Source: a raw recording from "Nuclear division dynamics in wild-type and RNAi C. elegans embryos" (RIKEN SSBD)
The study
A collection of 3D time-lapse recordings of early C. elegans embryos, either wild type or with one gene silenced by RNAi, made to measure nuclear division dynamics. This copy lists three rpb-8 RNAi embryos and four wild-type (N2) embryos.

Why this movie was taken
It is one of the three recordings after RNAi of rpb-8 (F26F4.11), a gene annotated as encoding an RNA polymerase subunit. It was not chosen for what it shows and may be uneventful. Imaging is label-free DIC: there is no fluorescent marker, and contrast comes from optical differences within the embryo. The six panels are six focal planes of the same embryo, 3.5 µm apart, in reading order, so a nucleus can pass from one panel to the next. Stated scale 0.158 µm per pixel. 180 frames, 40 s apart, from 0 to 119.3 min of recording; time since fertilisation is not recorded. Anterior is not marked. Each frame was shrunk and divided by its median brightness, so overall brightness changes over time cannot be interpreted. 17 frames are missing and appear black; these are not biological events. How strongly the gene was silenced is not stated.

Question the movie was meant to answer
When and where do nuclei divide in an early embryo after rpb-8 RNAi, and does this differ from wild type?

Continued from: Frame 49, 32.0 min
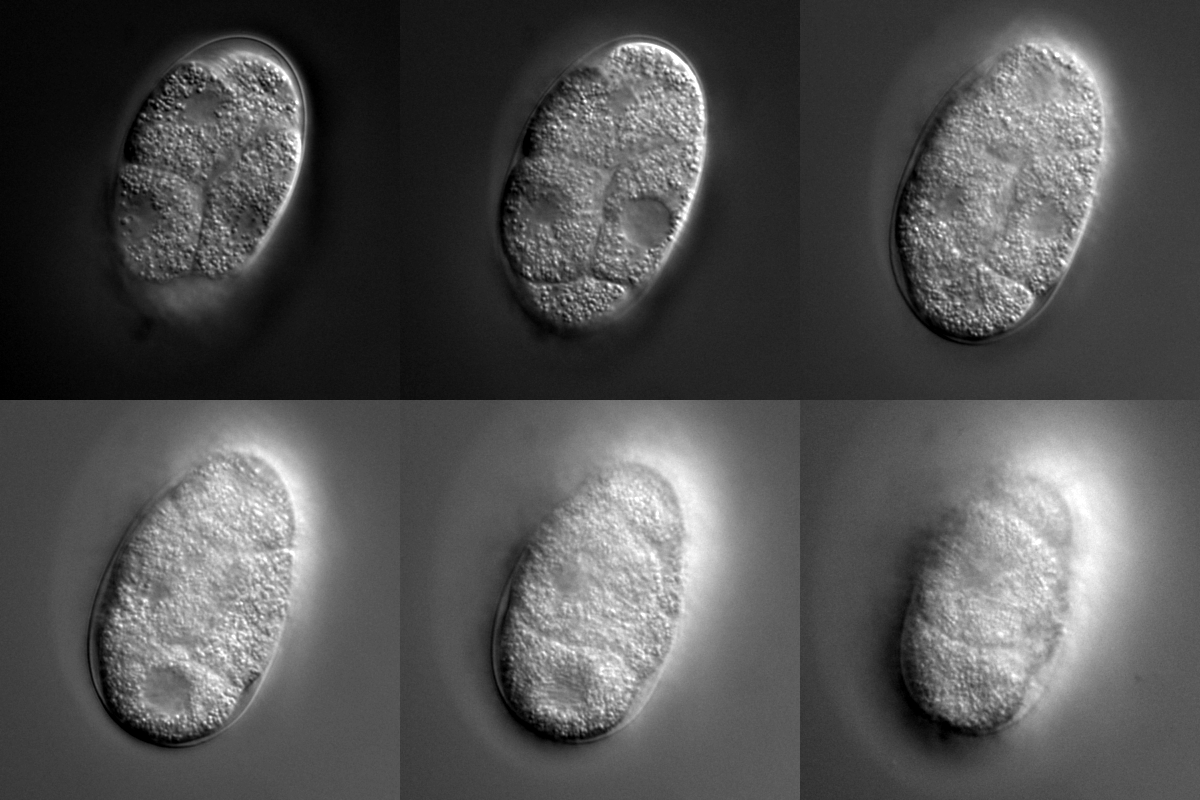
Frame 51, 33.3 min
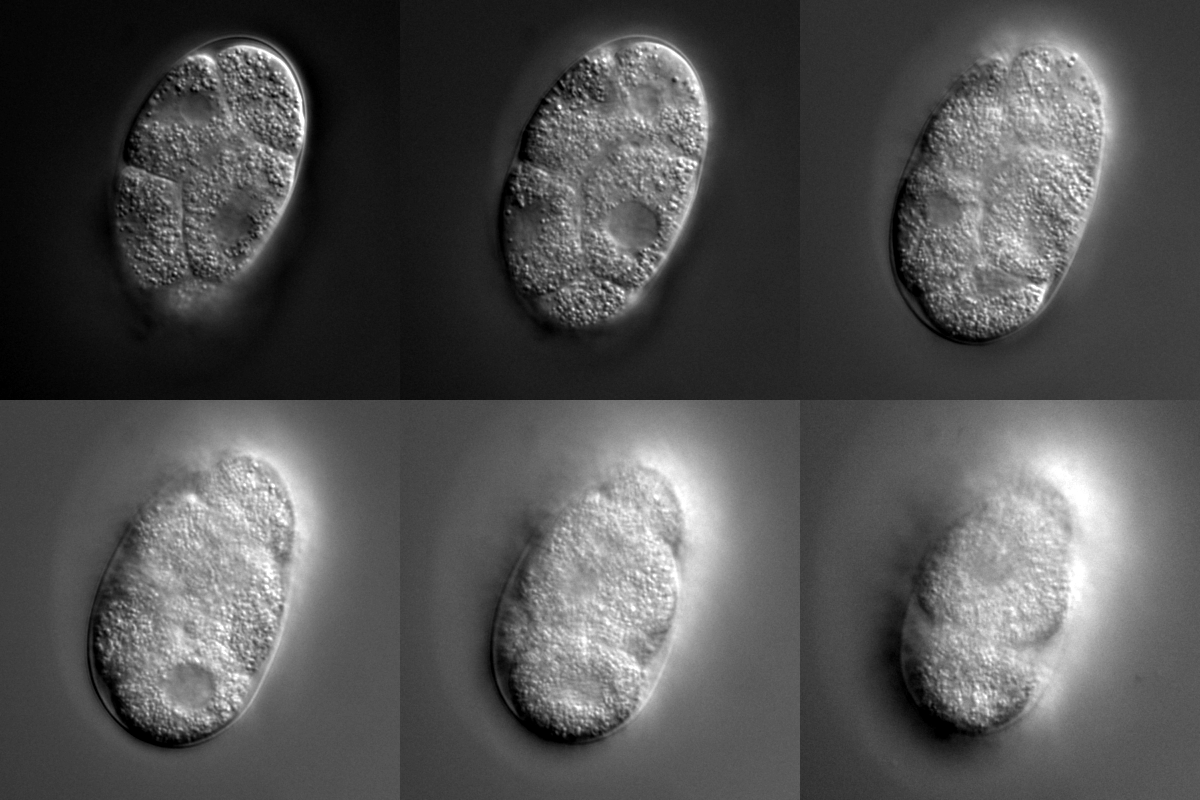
ABa and ABp have largely completed cytokinesis, giving an embryo of probably six cells. The notch at the anterior end deepened over 80 s into a continuous boundary in the first plane. It now separates an upper ABa daughter from the deeper one, which has moved into the anterior tip and shows its own clear area in the second plane. One ABp daughter lies on the outer flank of the upper planes, and the other is probably the cell whose clear area has sharpened in the sixth plane.

These positions support the skew noted earlier: in both pairs the deeper sister sits further forward. The flank ABp daughter now has a smooth, bounded nucleus in the third plane, so its nuclear envelope is probably already reforming.

EMS and P2 still have intact nuclei. P2's has shifted within its cell, away from the outer flank, perhaps as centrosomes are positioned before mitosis. The AB cells' head start therefore persists, with no division failure visible after rpb-8 RNAi.

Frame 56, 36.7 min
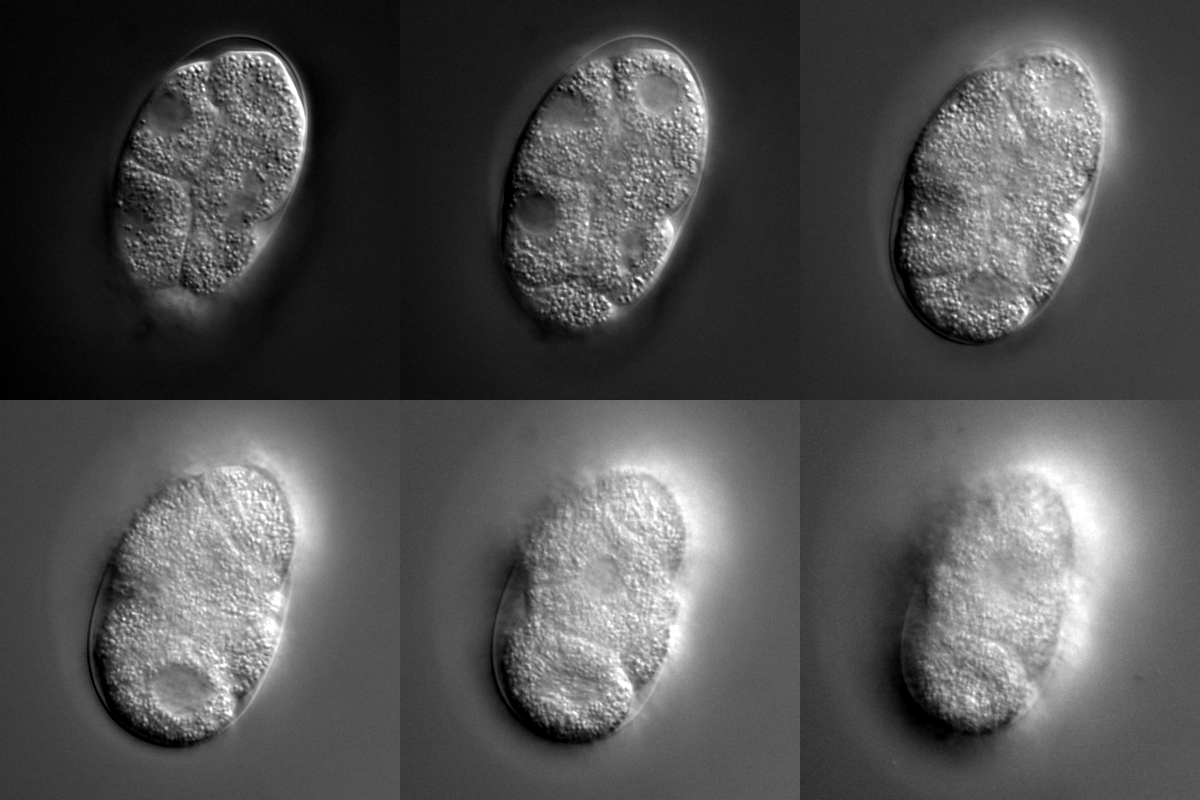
EMS has entered mitosis and begun cytokinesis, while P2 remains in interphase. EMS's nucleus lost its crisp outline over about 34–35 min, then became an elongated clear zone along its outer flank, probably the spindle. By 36.7 min a notch indents that flank, with separate clear areas in the first and second planes. The anterior part is presumably becoming MS and the part beside P2 becoming E, but the furrow is incomplete. In wild type, Wnt and Src signals from P2 help align this spindle anterior–posterior and make E endodermal; DIC can show the geometry, not the signalling.

All four AB granddaughters now have bounded nuclei, including a small one in the fifth plane that supports a completed deep ABp division. P2's nucleus has enlarged, probably through import and DNA replication. EMS's roughly 16-minute interval from P1's cleavage and the AB–EMS–P2 order show no gross rpb-8 RNAi arrest, though subtle slowing still needs wild-type comparison.

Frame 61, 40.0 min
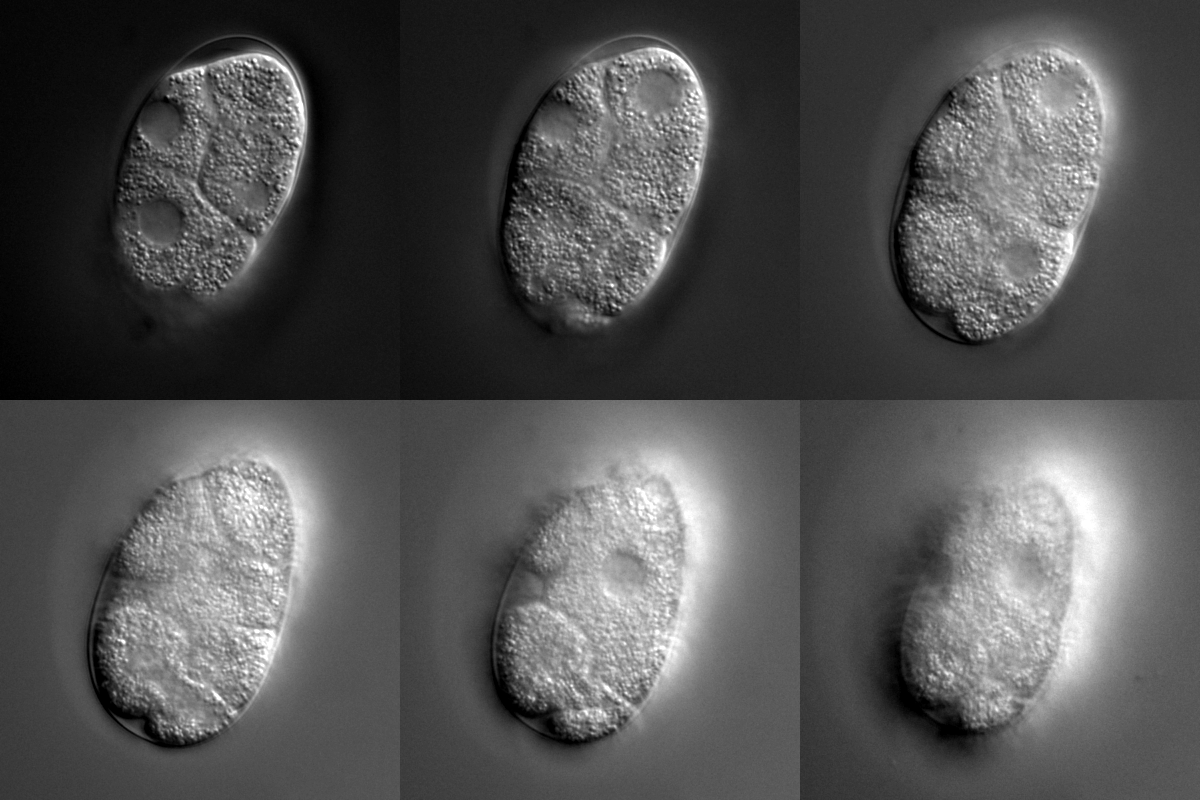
The embryo has completed EMS division and is cleaving P2, taking it to probably eight cells. EMS's notch became a boundary by about 38 min, with bounded nuclei in MS (first plane) and, by 40.0 min, E (third plane). The upper ABp daughter spread across the posterior first plane as E withdrew from it, so E has probably been displaced deeper.

P2's large nucleus shrank and lost its outline over 37.3–38.0 min, probably at envelope breakdown. An oblique division followed, and by 40.0 min a notch at the posterior pole separates a larger dorsal cell, presumably C, from a smaller one beside E, presumably P3. This fits another unequal division and the wild-type arrangement that keeps the germline cell beside gut precursor E, although cleavage may be incomplete.

The four AB granddaughters remain in interphase, with nuclei enlarging in both deep cells. P2's roughly 19-minute interval and lag behind EMS preserve lineage asynchrony, so no gross rpb-8 RNAi defect is visible.

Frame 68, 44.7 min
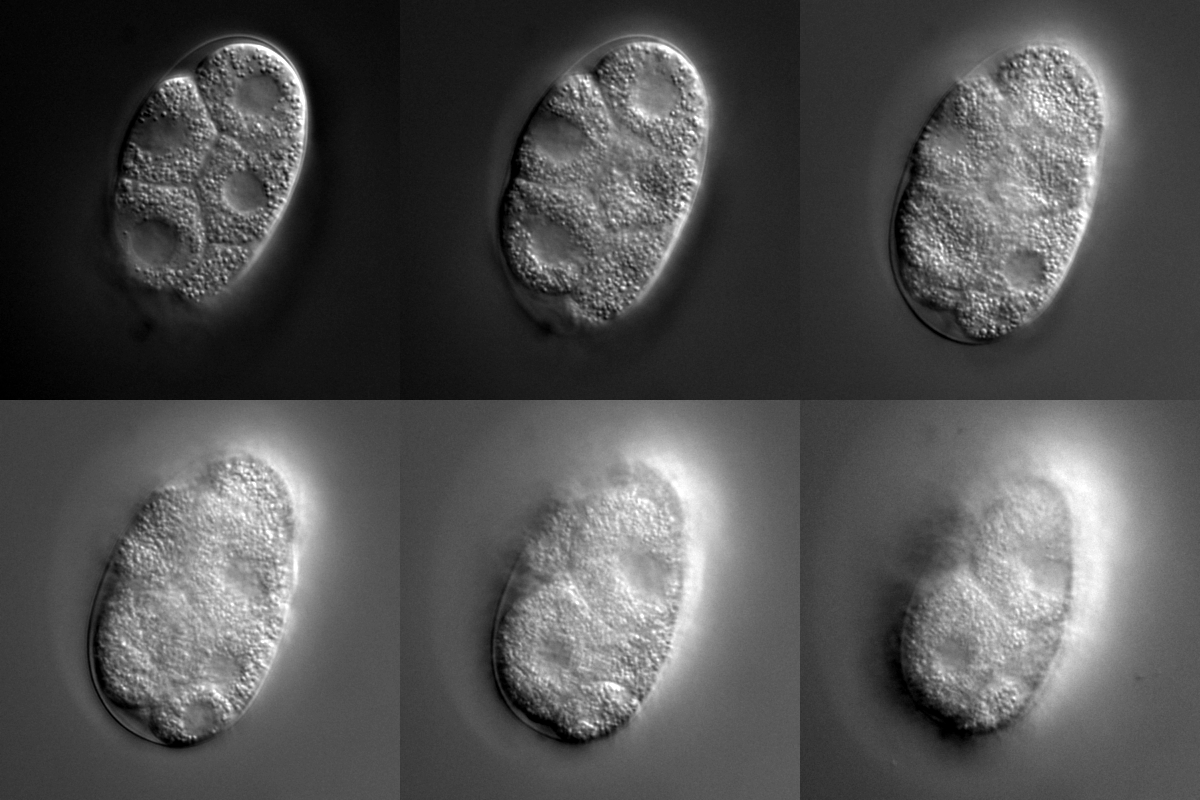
P2's division is now complete, so the embryo has eight cells, all in interphase or nearing mitosis. C has rebuilt a nucleus that became distinct in the fifth and sixth planes from about 43 min. By 44.7 min P3 holds a small bounded nucleus at the posterior pole in the fourth plane, confirming that P2's oblique furrow finished and gave a smaller germline cell.

The AB granddaughters are larger-nucleated than before, consistent with continued import and DNA replication. The anterior ABa daughter has spread up into the first plane, and the notch beside its sister has deepened. The deep ABp daughter's nucleus has moved toward the ventral flank and deeper. The upper AB cells' nuclei have softer outlines by 44.7 min, and their cells look rounder; this may be early mitosis, but no spindle or furrow is visible.

About 12–13 min after their birth, the AB cells show no clear arrest after rpb-8 RNAi. MS and E remain in interphase, keeping the lineages out of step.

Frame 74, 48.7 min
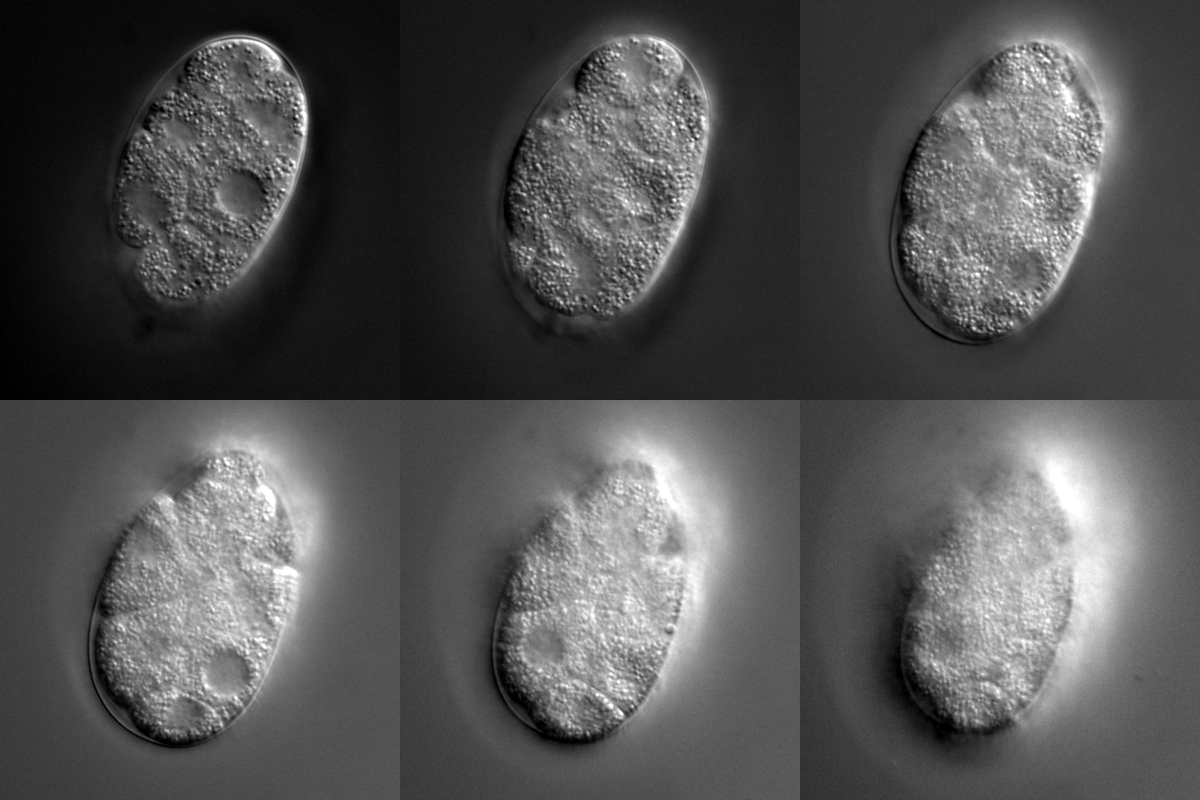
The AB lineage has entered its next synchronous mitosis and is dividing from four cells toward eight, while MS, E, C and P3 remain in interphase. The upper AB nuclei lost their crisp outlines by about 46–46.7 min, probably at envelope breakdown, confirming the early mitosis suspected earlier. The upper ABp daughter then formed an elongated clear zone, and by 48.7 min a notch cuts its dorsal flank between clear areas that lie roughly along the long axis. Notches on the anterior and ventral flanks in deeper planes suggest that its cousins are cleaving too, though separation of all eight daughters cannot be confirmed.

MS and E keep large, sharp nuclei. E's has sunk from the third plane to the fourth, and C's is now clearest in the fifth, probably as dividing AB neighbours push them. E's shift is not yet evidence of gastrulation, which normally follows E's division.

The AB interval, about 15–16 min, barely exceeds the previous 14 min, so rpb-8 RNAi still causes no gross delay.

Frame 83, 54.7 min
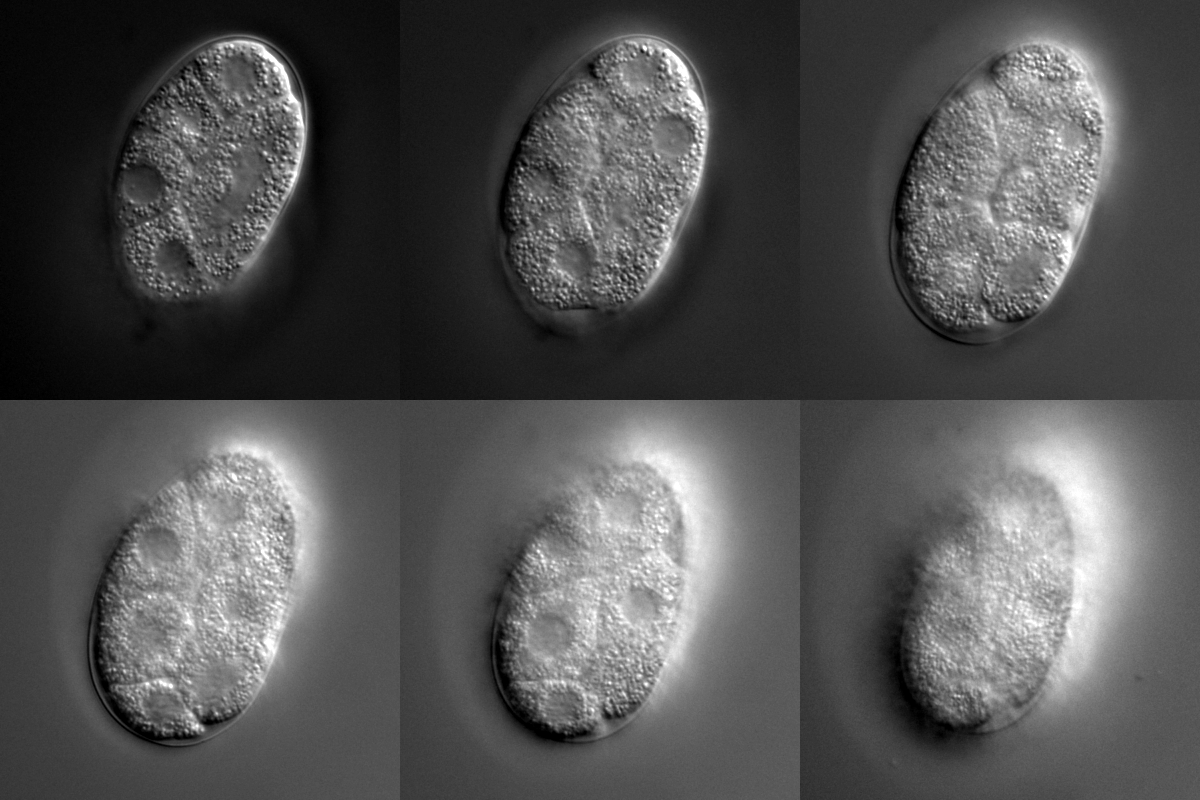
The embryo has completed the AB round, taking it to probably 12 cells, and the EMS daughters are now starting mitosis. The AB furrows resolved into boundaries while nuclei rebuilt. By 54.7 min, bounded AB nuclei lie along the dorsal flank and posterior in the first plane, at the anterior tip and ventral flank in the second, and in both flanks of deeper planes, although not all eight can be counted confidently.

MS leads the next division. Its nucleus was still bounded at 53.3 min, but by 54.7 min has become an elongated clear zone roughly along the long axis, probably a forming spindle, without a furrow. E's nucleus returned from the fourth plane toward the third, supporting passive displacement rather than gastrulation, and its outline is now softening. C and P3 keep bounded nuclei.

MS's roughly 18-minute interval shows no gross delay. In other work, loss of zygotic transcription disrupts E-daughter timing and ingression, making E's next cycle a stronger test of rpb-8 RNAi.

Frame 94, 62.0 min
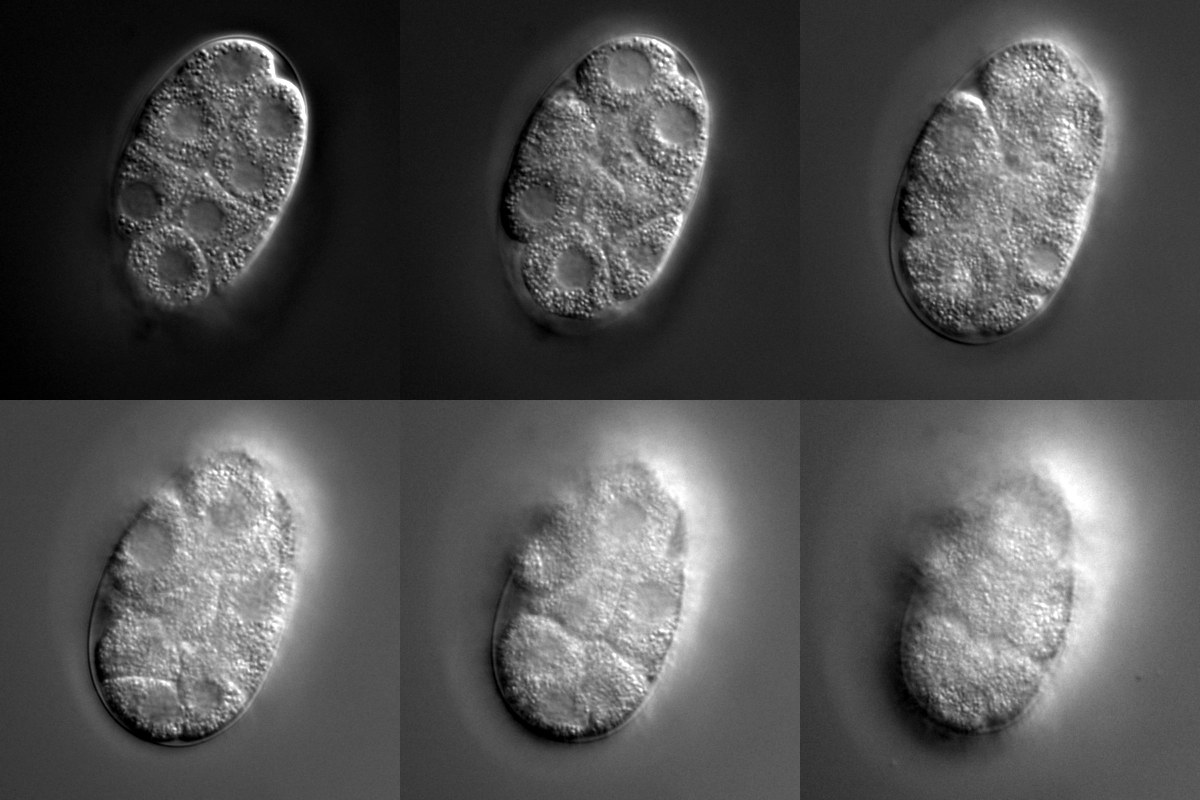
The embryo has divided MS, E and then C, bringing it to probably 15 cells. MS's spindle region was followed by a ventral notch at 56.0 min; its two daughters now have bounded nuclei next to each other in the first plane. E cleaved almost together with MS: its softened nucleus disappeared and a posterior-ventral notch formed by 57.3 min. Probable Ea has a nucleus in the second and third planes, and Ep a more posterior one in the fourth. C followed 2–4 min later. Its large nucleus lost its outline by about 58.7 min, and by 60.6 min a cleft from the dorsal flank in the fifth plane separated its posterior daughter.

AB nuclei remain bounded and have enlarged, presumably preparing for mitosis. P3 shows no furrow, keeping the germline cell last.

Intervals of about 19–21 min for all three lineages show no gross rpb-8 RNAi arrest. Ea and Ep remain near the surface; in wild type they pause and ingress, processes that require zygotic transcription, so they provide the next test.

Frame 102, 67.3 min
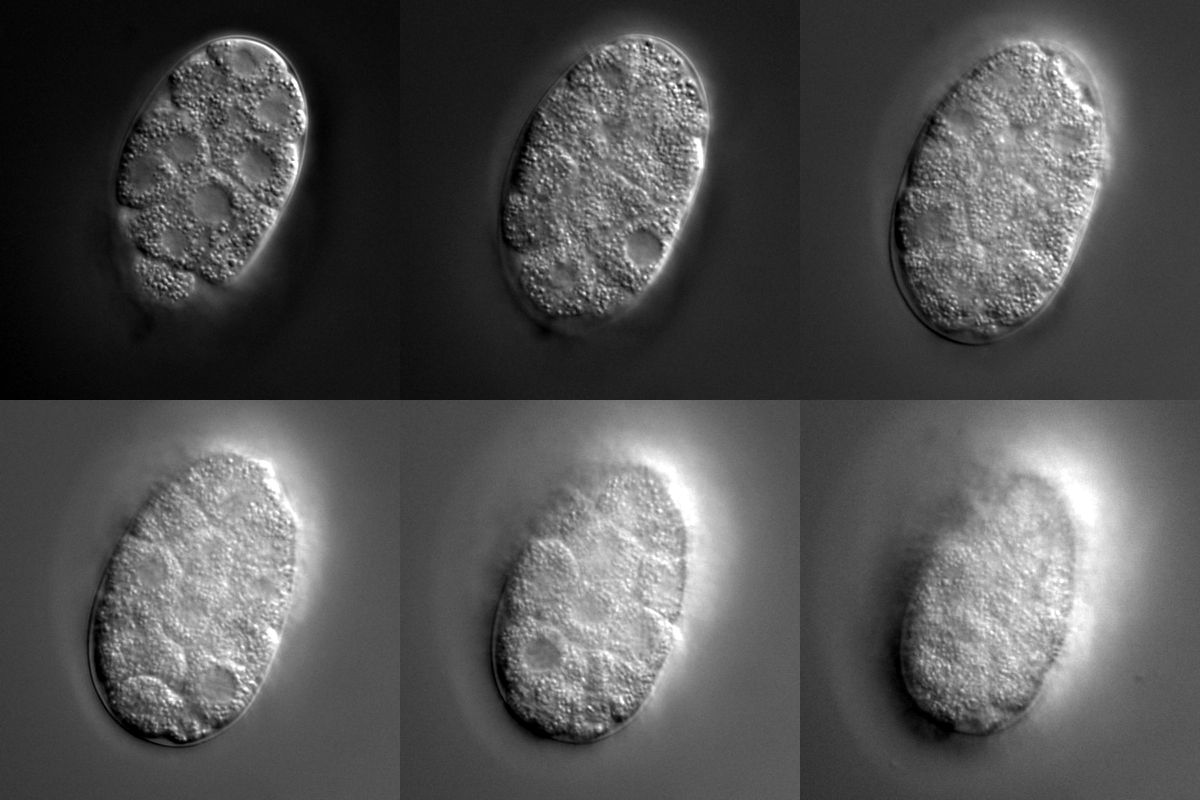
The AB lineage has gone through another near-synchronous mitosis, while the gut precursors and MS daughters stay in interphase. Most AB nuclei lost their outlines over about 64.0–65.3 min, probably at envelope breakdown. A posterior AB cell lagged slightly, keeping a visible nucleus at 65.3 min. By 67.3 min smaller nuclei are re-forming beneath the dorsal and anterior surface, and a cleft cuts the lagging cell. If all eight divided, the embryo has about 23 cells, though they cannot all be counted. The reshaping cells also filled the deep anterior-dorsal notch, probably by elongating and packing against the shell.

The roughly 17–18-minute AB interval is slightly longer than the last, but AB cycles lengthen in wild type too, so it does not establish an rpb-8 RNAi effect.

Probable Ea and Ep retain sharp nuclei about 10 min after birth. Ea's has shifted from the third plane to the second, probably pushed by neighbours, and neither has clearly ingressed. In wild type ingression starts at about 26 cells, so its absence is not yet a defect.

